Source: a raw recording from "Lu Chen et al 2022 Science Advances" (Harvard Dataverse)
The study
Six awake, head-fixed mice were each filmed with a miniscope and a behaviour camera in six sessions: air, heat or von Frey filament stimuli to the face, with whiskers full or trimmed off. Another 18 sessions used fibre photometry. The authors' code scores stimuli, whisking and wiping.

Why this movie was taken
It is one session of that set: C57 mouse c2h4 on a wheel, whiskers trimmed off, with noxious hand-held 0.4 g von Frey pokes (under 1 s) to the whisker pad every 20-30 s. Stimulus times were not deposited; the tool or a fingertip may enter the camera panel. One-photon imaging of synapsin-GCaMP6f (brighter = more calcium) in layer 2/3 of barrel cortex, around the C2 barrel. Large left panel: smoothed local dF/F, broad background changes subtracted; black = each pixel's 30th percentile, white = +9.0%. Vessel outlines there can come from motion or blood volume. Top right: raw fluorescence, same field, half size. Bottom right: camera view; whisk cycles not resolved. Brain panels are rigidly motion-corrected, contrast fixed. 160 frames, 0.2 s each (mean of 4), 117.0-149.0 s of a 19-min recording. Camera sync is approximate; sub-second lags are unreliable. Pixel size unknown. The excerpt was not chosen for content and may be uneventful.

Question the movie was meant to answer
Does local calcium activity in barrel cortex change around pokes or the mouse's own movements, and if so where and when?

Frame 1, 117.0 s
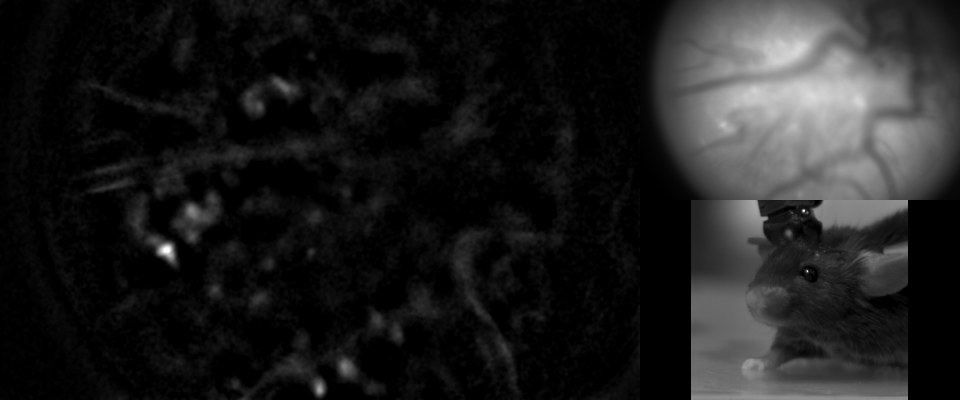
Neurons in layer 2/3 of barrel cortex receive touch and noxious input from the opposite side of the face, relayed from trigeminal afferents through brainstem and thalamus, partly by way of layer 4. They also receive motor and arousal-related input, so a poke and the mouse's reaction to it could both drive them. Spiking opens voltage-gated calcium channels, and GCaMP6f reports the calcium rise, with a decay that outlasts the spikes. Synapsin drives the sensor in excitatory and inhibitory neurons alike, and one-photon light mixes somata with neuropil. With the whiskers trimmed, a filament mainly engages pad skin and follicle stumps, testing whether mechanical input recruits local ensembles without normal whisker contact.

At present activity is sparse, as is typical of layer 2/3 in awake mice. One compact source is strongly active beside a dimmer cluster on one side of the long vessel; a weaker curved pair lies across it, and a few small sources glow near the field's edge. These are probably single neurons or small groups. Faint signal along vessels more likely reflects motion or blood volume. The mouse is open-eyed, a forepaw down, with no filament visible, so this activity is probably ongoing, though an earlier poke cannot be excluded.

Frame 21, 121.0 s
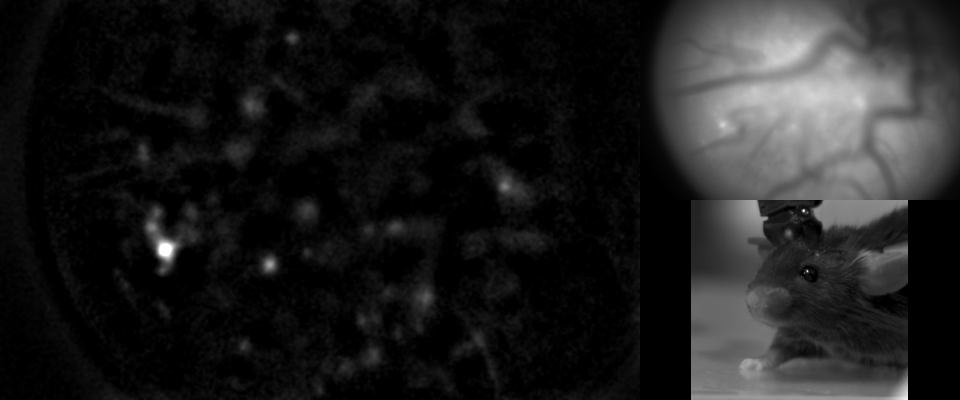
Layer 2/3 neurons are taking turns rather than firing as one population. A source between the long vessel and the field's centre, and another toward the branching vessels, rise by 118.4 s, peak near 119 s, then fade over about two seconds. That is slower than GCaMP6f's decay after a brief burst, so spiking probably tapered off or out-of-focus neuropil contributed. The curved pair and the dimmer cluster weaken too. The strongest source dims until 119.6 s, then surges by 120.4 s and is brightest at 121.0 s, also standing out in raw fluorescence, while a separate compact source switches on nearby. The surge probably reflects renewed spiking, perhaps with a close neighbour joining in.

The mouse holds its posture throughout. A bright object, possibly the experimenter's fingertip or tool, enters low beside the body only at 121.0 s, away from the whisker pad. The surge was already under way, so visible contact does not explain it; ongoing cortical activity or unresolved whisking remain possible.

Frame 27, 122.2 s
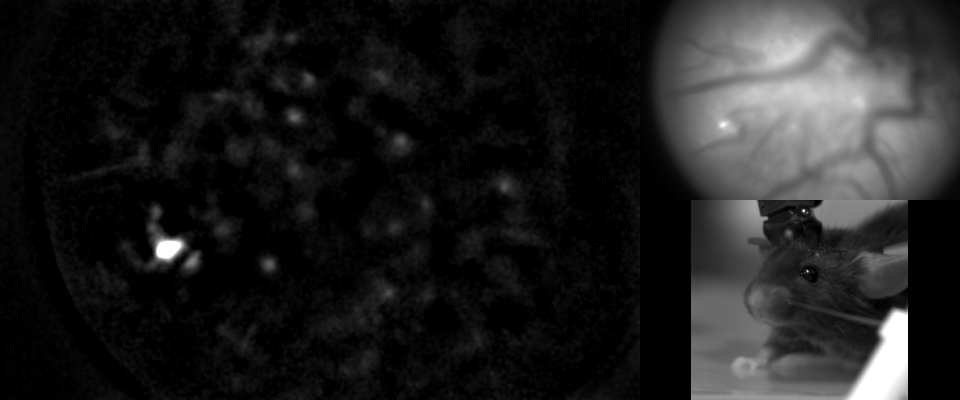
The pad's mechanosensory and nociceptive afferents are probably being engaged now, but layer 2/3 answers with no field-wide surge. A filament crosses the cheek by 121.2 s and its tip lies at or near the rear of the whisker pad from about 121.4 s, so the bright object seen earlier was its holder or the hand guiding it. Depth and force cannot be read, so contact is likely rather than certain.

The strongest neuron or small group keeps gaining calcium, evident in raw fluorescence too. Because its rise began before the filament arrived, a poke may have sustained it but did not start it. By 122.0–122.2 s a close neighbour joins it and several faint sources appear on both sides of the long vessel, while the separate compact source fades. This is weak, scattered recruitment, possibly touch-driven, or tied to the slight snout and forepaw movement at 122.2 s.

The vessel outlines swell from 121.2 to 121.8 s, then recede, which suggests brief brain motion or blood volume change rather than spiking.

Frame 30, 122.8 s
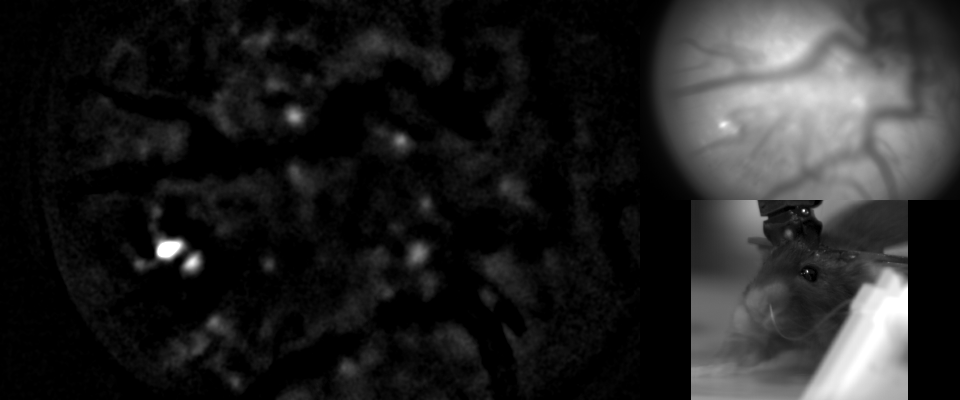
The whisker pad is now under real load, and the mouse is already reacting. The filament, straight until 122.4 s, bows by 122.6 s and curves deeply at 122.8 s. A buckled von Frey hair delivers roughly its rated force, so pad mechanoreceptors and probably nociceptors are firing. A forepaw blurs from 122.4 s, before the bend is visible, and is held against the front of the snout at 122.8 s, while the ear swings back or is partly hidden: probably a quick wipe or a swat at the filament.

Among distinct sources, layer 2/3 responds locally. The strongest source has levelled off in raw fluorescence, its close neighbour brightens steadily, and a source toward the branching vessels emerges at 122.4 s and strengthens. The separate compact source keeps fading. These gains suggest added spiking in a few neurons, but touch, paw movement and arousal now overlap and cannot be separated.

Raw fluorescence of the whole field also rises, by about 4% since 122.4 s. The vessels lose no light; they look dark because the tissue between them brightens more. A larger blood volume would dim tissue, so diffuse neuropil calcium is a real candidate, though a focus shift as the mouse moves could contribute.

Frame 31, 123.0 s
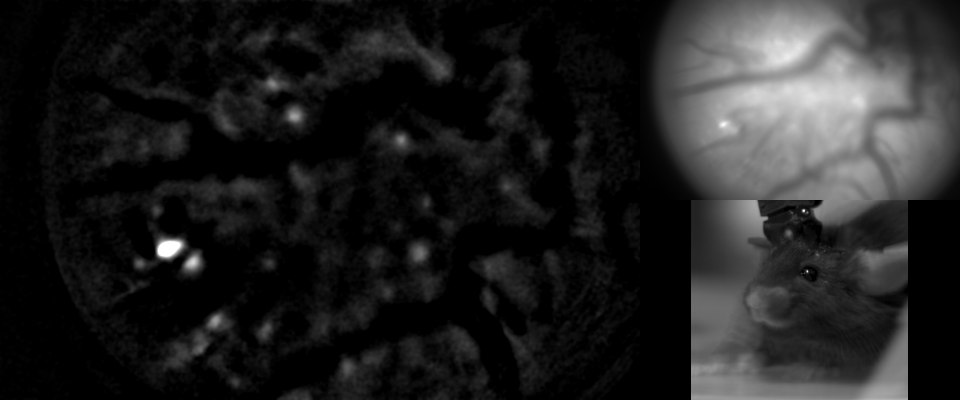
The poke ends here, and the cortex keeps the same small set of bright sources rather than switching them on or off with contact. The filament has left the whisker pad and its holder is withdrawing past the body, so pad afferents lose their load. A blurred forelimb still streaks down in front of the snout to a paw near the floor, so a fast wipe stroke has probably just finished. The pinna is broad and forward, while the pad looks rounder, perhaps from muscle contraction as the mouse recovers.

The strongest source has just begun to dim in raw fluorescence; its close neighbour and the source toward the branching vessels stay bright. GCaMP6f decay can carry signal over 0.2 s, so this does not prove continued firing. A small source beyond the long vessel and a few near the field's lower edge strengthen modestly, possibly late touch-, movement- or arousal-driven spiking.

The raw field is now about 5% brighter than at 122.4 s. Tissue gained roughly twice as much as the vessels, so the spreading dark outlines are mostly tissue brightening around them. Rising blood volume would do the opposite to tissue; neuropil calcium, a focus shift during the reaction, or both fit better.

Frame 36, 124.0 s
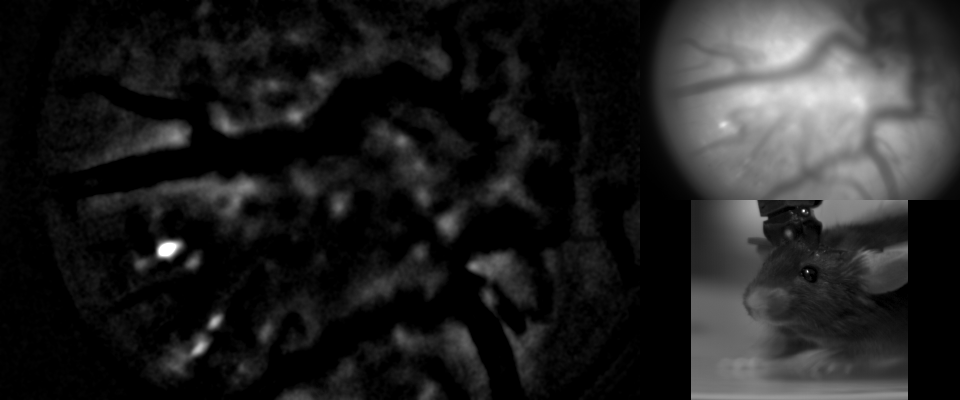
The mouse has probably started walking or running on the wheel after the poke: its forepaws alternate between planted and blurred and reach forward again by 124.0 s, with the filament gone. These steps stay low, whereas the forepaw at 122.8 s reached the snout, so that lift was more likely a brief wipe or swat than a first stride.

Layer 2/3 changes members rather than switching on together. The close neighbour of the strongest source fades steadily, as does the source beyond the long vessel, which fits tapering spiking and GCaMP6f decay after the poke. The strongest source has lost over a third of its rise in raw fluorescence since about 122.5 s. That is slower than GCaMP6f decay alone, so its firing is probably winding down. The pair near the lower edge brightens by about 123.4 s, and a source at the vessel fork emerges then and strengthens, possibly driven by locomotion or arousal.

The long vessel and its side branch now lose light themselves while nearby tissue holds steady, and the long vessel has begun to widen. This favours dilation and rising blood volume, known to accompany locomotion in nearby limb cortex (PMC7556878), over brief brain motion. The adjoining diffuse brightening is weak evidence of spiking in particular cells.

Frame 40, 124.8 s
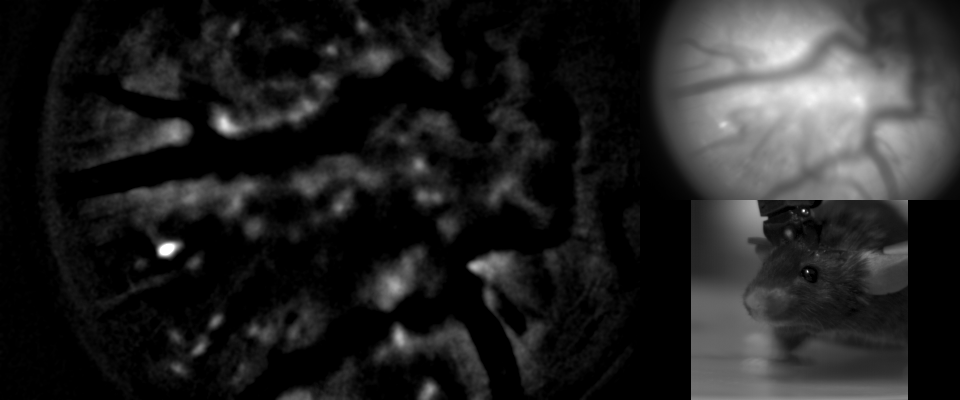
The mouse is now in sustained locomotion, and layer 2/3 activity is shifting toward a different set of sources nearly two seconds after the poke. Its forepaws keep cycling low between planted and blurred, and by 124.6–124.8 s its back arches up behind the fixed head, as in vigorous running or pushing against the wheel. No paw rises to the face during these strides.

The pair near the lower edge fades steadily, so its activation was brief. The source at the vessel fork strengthens from 124.4 s, and a broader patch beside the branching vessels builds through 124.8 s, probably several neurons or active neuropil. The strongest source has lost about half its rise in raw fluorescence, a slow fall that suggests tapering rather than sustained firing. Running-related arousal or motor input could drive the newcomers, though delayed poke effects remain possible.

Several small sources beyond the long vessel appear together at 124.8 s, as the back arches; a slight brain shift could contribute. The vessels are near their darkest and the long vessel is about 15% wider than before the poke, consistent with dilation early in the run.

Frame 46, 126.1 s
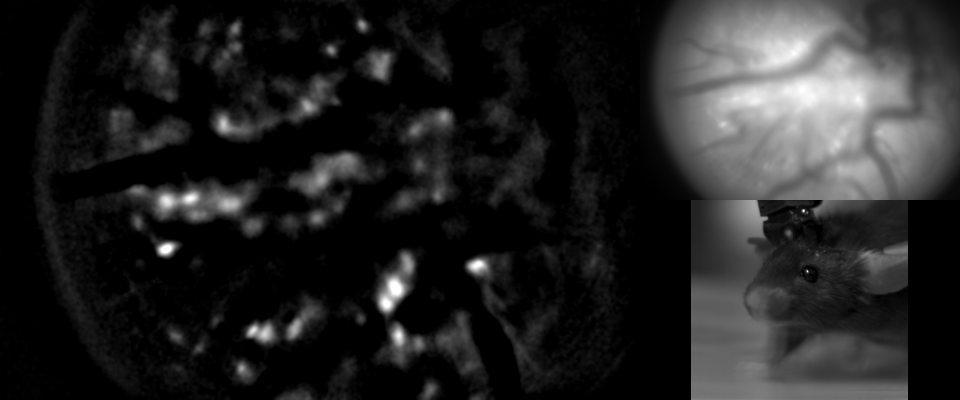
Running is now accompanied by the broadest layer 2/3 recruitment so far, about three seconds after the poke ended. Several groups gain calcium over roughly a second instead of flashing together. The patch beside the branching vessels sharpens into at least two intense cores, so it probably contains several spiking neurons as well as neuropil. A chain of sources along the long vessel builds steadily. Near the lower edge, one source switches on by 125.1–125.3 s, then eases by 126.1 s as its neighbours strengthen. The earlier strongest source has by now lost most of its rise in raw fluorescence.

The forepaws keep stepping and no filament returns, which favours locomotion or arousal as the drive, though a delayed effect of the poke remains possible. The small sources beyond the long vessel persist, making a momentary brain shift at 124.8 s less likely. The compact source at the vessel fork brightens while the diffuse glow beside it fades, a pattern suggesting local spiking more than blood volume change. The vessels remain dark, so the sources bordering them are less certain.

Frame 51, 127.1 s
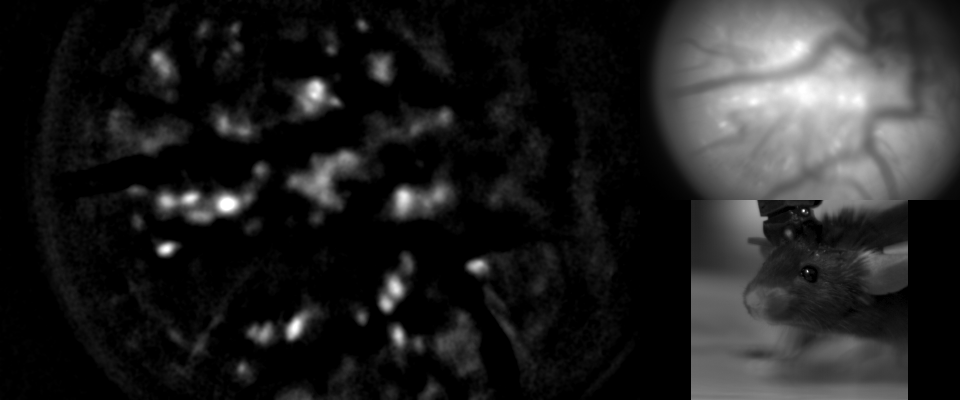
Layer 2/3 stays broadly engaged during the run, but firing is passing from some neurons to others while diffuse signal gives way to compact sources. One end of the chain along the long vessel intensifies steadily, as does a compact source on the vessel's far side. Another, between the long vessel and the fork, grows out of faint haze from about 126.5 s and is distinct by 127.1 s. These gradual gains over half a second or more suggest repeated spiking summing in GCaMP6f rather than one brief burst.

Meanwhile the intense cores beside the branching vessels and the source at the fork dim, probably as their firing tapers. Near the lower edge, one neighbour strengthens while the other weakens slightly. Opposite changes in nearby sources argue against a shared brain shift or blood volume change, although the fading haze could reflect either neuropil or blood volume.

The forepaws keep cycling and no filament returns, so running or arousal remains the likelier drive four seconds after the poke, but no source visibly follows individual steps.

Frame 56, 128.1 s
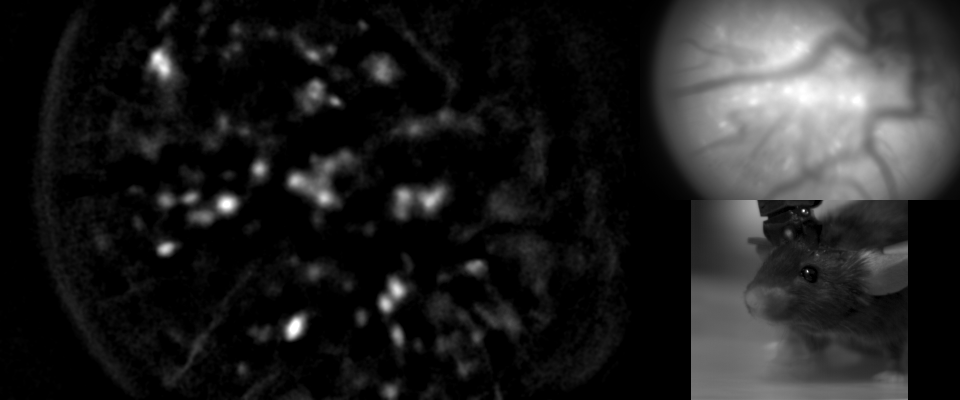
Layer 2/3 stays active about five seconds after the poke, but its ensemble is being sorted into neurons that keep firing and others that taper off. The source across the long vessel that led a second ago dims steadily, as do a nearby pair and one end of the chain, at a pace too slow for GCaMP6f decay after a single burst, so their spiking probably wound down gradually. Meanwhile the chain's opposite end brightens, the hazy patch beside it resolves into two cores, and a source near the field's edge strengthens. Near the lower edge, one neighbour stays intense while the other nearly vanishes.

The vessels partly lose their dark outlines and the haze beside them thins or breaks up, suggesting that the running-related blood volume change is easing, though a small brain shift could contribute. The forepaws still step, with less blur by 128.1 s, so the mouse may be slowing. No filament or face wipe appears, leaving running or arousal the likelier drive.

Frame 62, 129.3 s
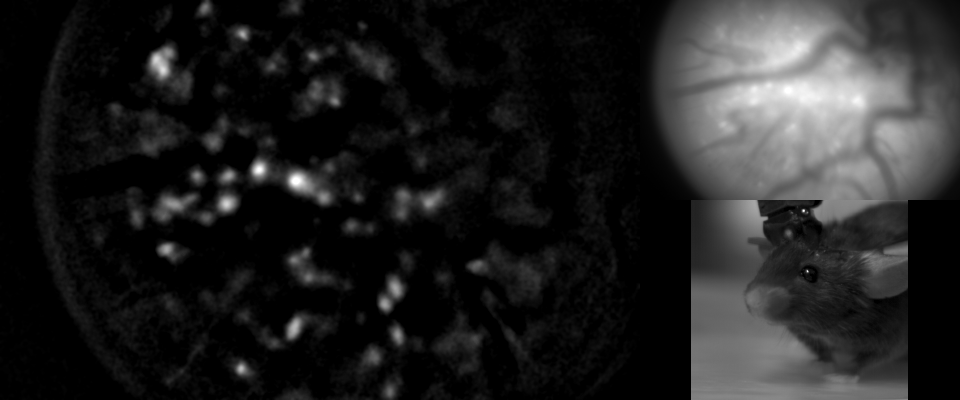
The mouse appears to be pausing its run, while layer 2/3 narrows its activity to fewer strongly active sources instead of shutting off. After a last forepaw placement at 128.3–128.5 s, its paws draw under the chest and stay planted from about 128.9 s, with no filament or face wipe visible.

Several running-period sources fade together over about a second: the intense one near the lower edge, the close pair beyond it and the cores beside the branching vessels. This gradual loss fits falling spike rates plus GCaMP6f decay, perhaps as locomotor or arousal drive weakens. Yet one source near the field's centre strengthens steadily while its partner dims, and a small source near the lower edge switches on by 128.9 s. Such opposite changes suggest local spiking rather than a shared optical change.

The long vessel darkens again from 128.9 s and haze returns beside it, but it stays as narrow as before the poke, and the whole raw field dips at the same time. The dilation that accompanied the run has therefore probably ended, and this renewed darkening more likely reflects a brief focus shift or swing in blood volume.

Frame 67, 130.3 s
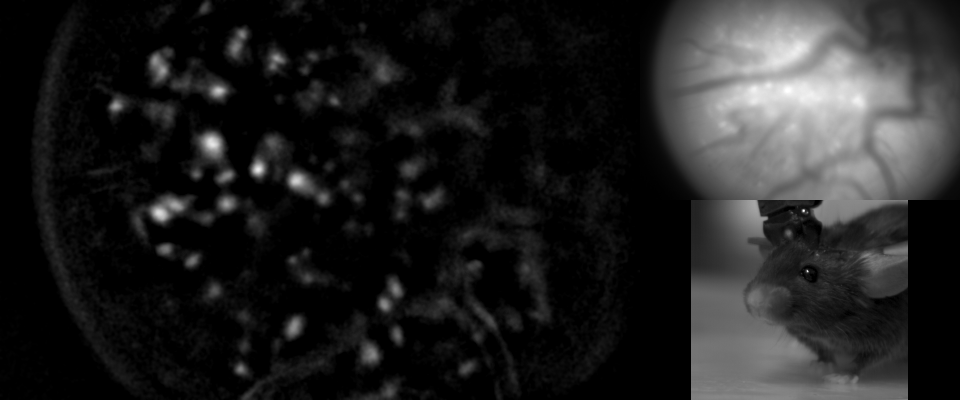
Layer 2/3 keeps reshuffling its active neurons while the mouse stays still, so continued stepping is not needed for new recruitment. The forepaws remain planted beneath the chest, with no filament or face wipe visible; whisker-pad movement is unresolved.

A source bordering the long vessel gains calcium steadily from 129.5 s and becomes one of the brightest by 130.3 s. Others farther across the vessel and near the field's edge also build, as does one core of the cluster on the opposite side. These gradual gains suggest repeated spiking, perhaps under lingering arousal or internally generated activity. The strong source near the field's centre dims slowly, and the small one near the lower edge fades, so their firing probably tapered.

The long vessel loses its dark outline, and from 129.9 s the branching vessels turn bright. This fits blood volume falling after the run, or a brain shift as posture settles, rather than spiking. Vessel recovery may unmask some of the bordering source's signal, but not explain the gains away from vessels.

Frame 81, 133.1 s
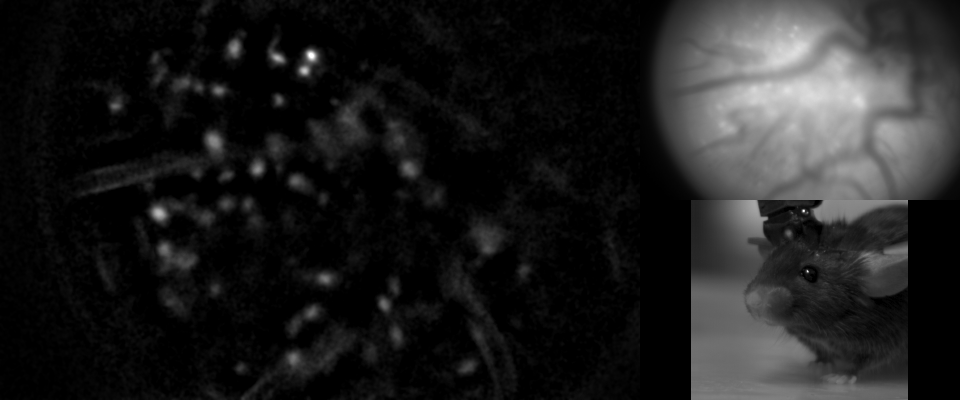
Layer 2/3 rallies briefly after the run and then thins out, with a few neurons still starting to fire one after another. The rally peaks near 131.3 s, when the most intense sources cover more of the field than at 130.3 s; by 133.1 s most of that signal is gone. The source bordering the long vessel gains calcium until about 131.3–131.7 s, then falls sharply by 132.7 s. A source nearer the large vessel trunk rises from 130.7 s, peaks near 131.3 s and declines. Beyond the long vessel, one member of a close pair brightens by 131.3 s. Its neighbour emerges at 132.1 s and becomes the stronger by 132.7–133.1 s, probably two neurons spiking in sequence.

The mouse's trunk shifts briefly at 131.3 s with its forepaws still under the chest. Most of the rally's sources were already rising, so that movement did not start them. No filament appears, so ongoing activity or arousal is the likelier drive, with unseen whisking possible.

The long vessel now turns bright, but the raw field dims by several per cent between 130.3 and 133.1 s. Falling blood volume alone would brighten it, so fading neuropil calcium or a focus shift probably contributes to the shared dimming, though not easily to the pair's rise.

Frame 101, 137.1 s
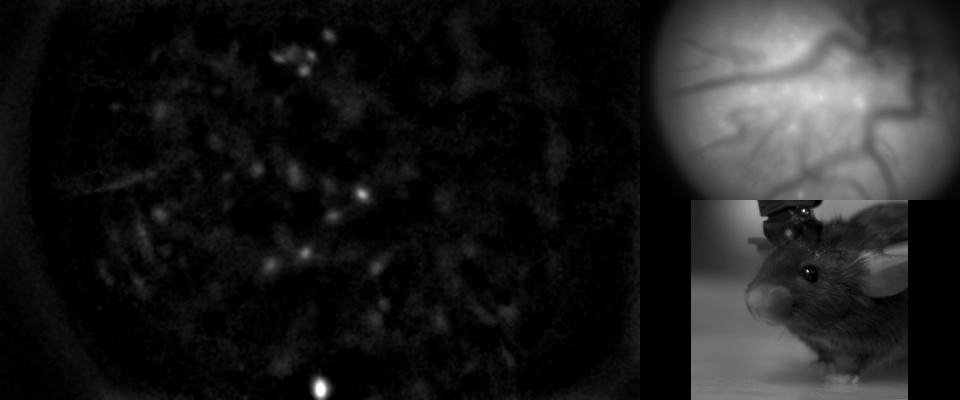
With the mouse at rest, layer 2/3 is returning to sparse activity, now carried by a few strong, newly active neurons. Most sources left from the run, including those along the long vessel and the close pair beyond it, fade over about four seconds. That is much slower than GCaMP6f's decay, so their firing probably wound down gradually. Meanwhile one source near the field's centre emerges at about 134.5 s and stays bright. Another at the lower edge appears by 134.7 s, is intense by 135.7 s and remains so, which implies sustained or repeated spiking. Two weaker sources below the centre stand out by 137.1 s.

The forepaws stay planted and no filament appears. The trunk shifts briefly at 135.3 s, as the lower-edge source intensifies but after it came on, so ongoing cortical activity is the likeliest starting drive, though unseen whisking is possible.

The vessels brighten at 133.7 s, fade by 134.5 s, return at 135.7 s and fade again, and the raw field rises and falls with them by several per cent. Sideways brain shift is very small here, so swings in blood volume or focus fit better, and bright outlines at one moment are poor evidence of a lasting change.

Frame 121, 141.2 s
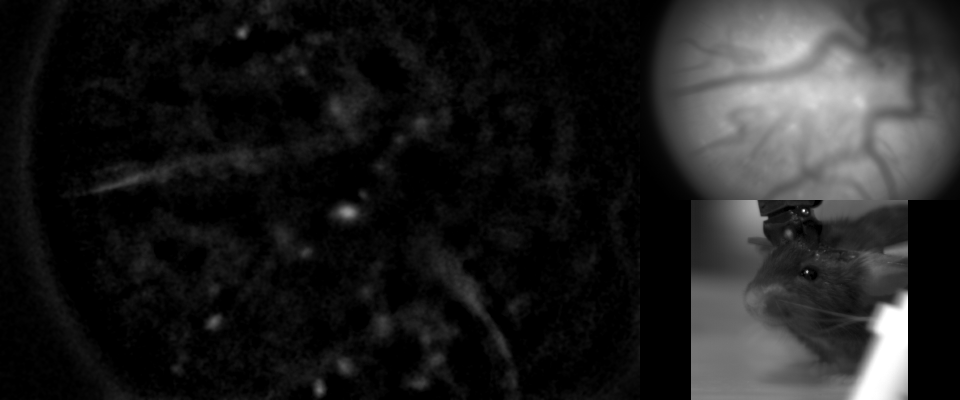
Pad afferents are probably being loaded by a second poke, yet distinct layer 2/3 sources again show only turnover among a few neurons. The filament lies across the cheek by 139.3 s, reaches the rear of the pad by about 140.4 s, and at 141.2 s looks doubled and bowed, probably buckling or sliding. The mouse keeps its paws planted through 141.0 s; by 141.2 s they are blurred and the pinna is swept back or partly hidden, perhaps a defensive reaction starting.

A small source below the long vessel switches on between 140.1 and 140.4 s, just as the tip reaches the pad, and weakens by 141.2 s: the best-timed candidate here for a touch response, although one coincidence cannot prove it. It lies where a lower-edge source was active after the first poke. The lower-edge source that dominated at 137.1 s fades steadily, having begun before contact. A source near the field's edge brightens from 138.5 s, peaks near 139.1 s, then fades. Near the centre, one neuron dims while its neighbour gains from about 139.1 s, before contact, and stays strong; contact may sustain it but did not start it.

The vessels stay bright, though unevenly, from 137.7 s, so a lasting blood volume fall may contribute alongside brain or focus shifts.

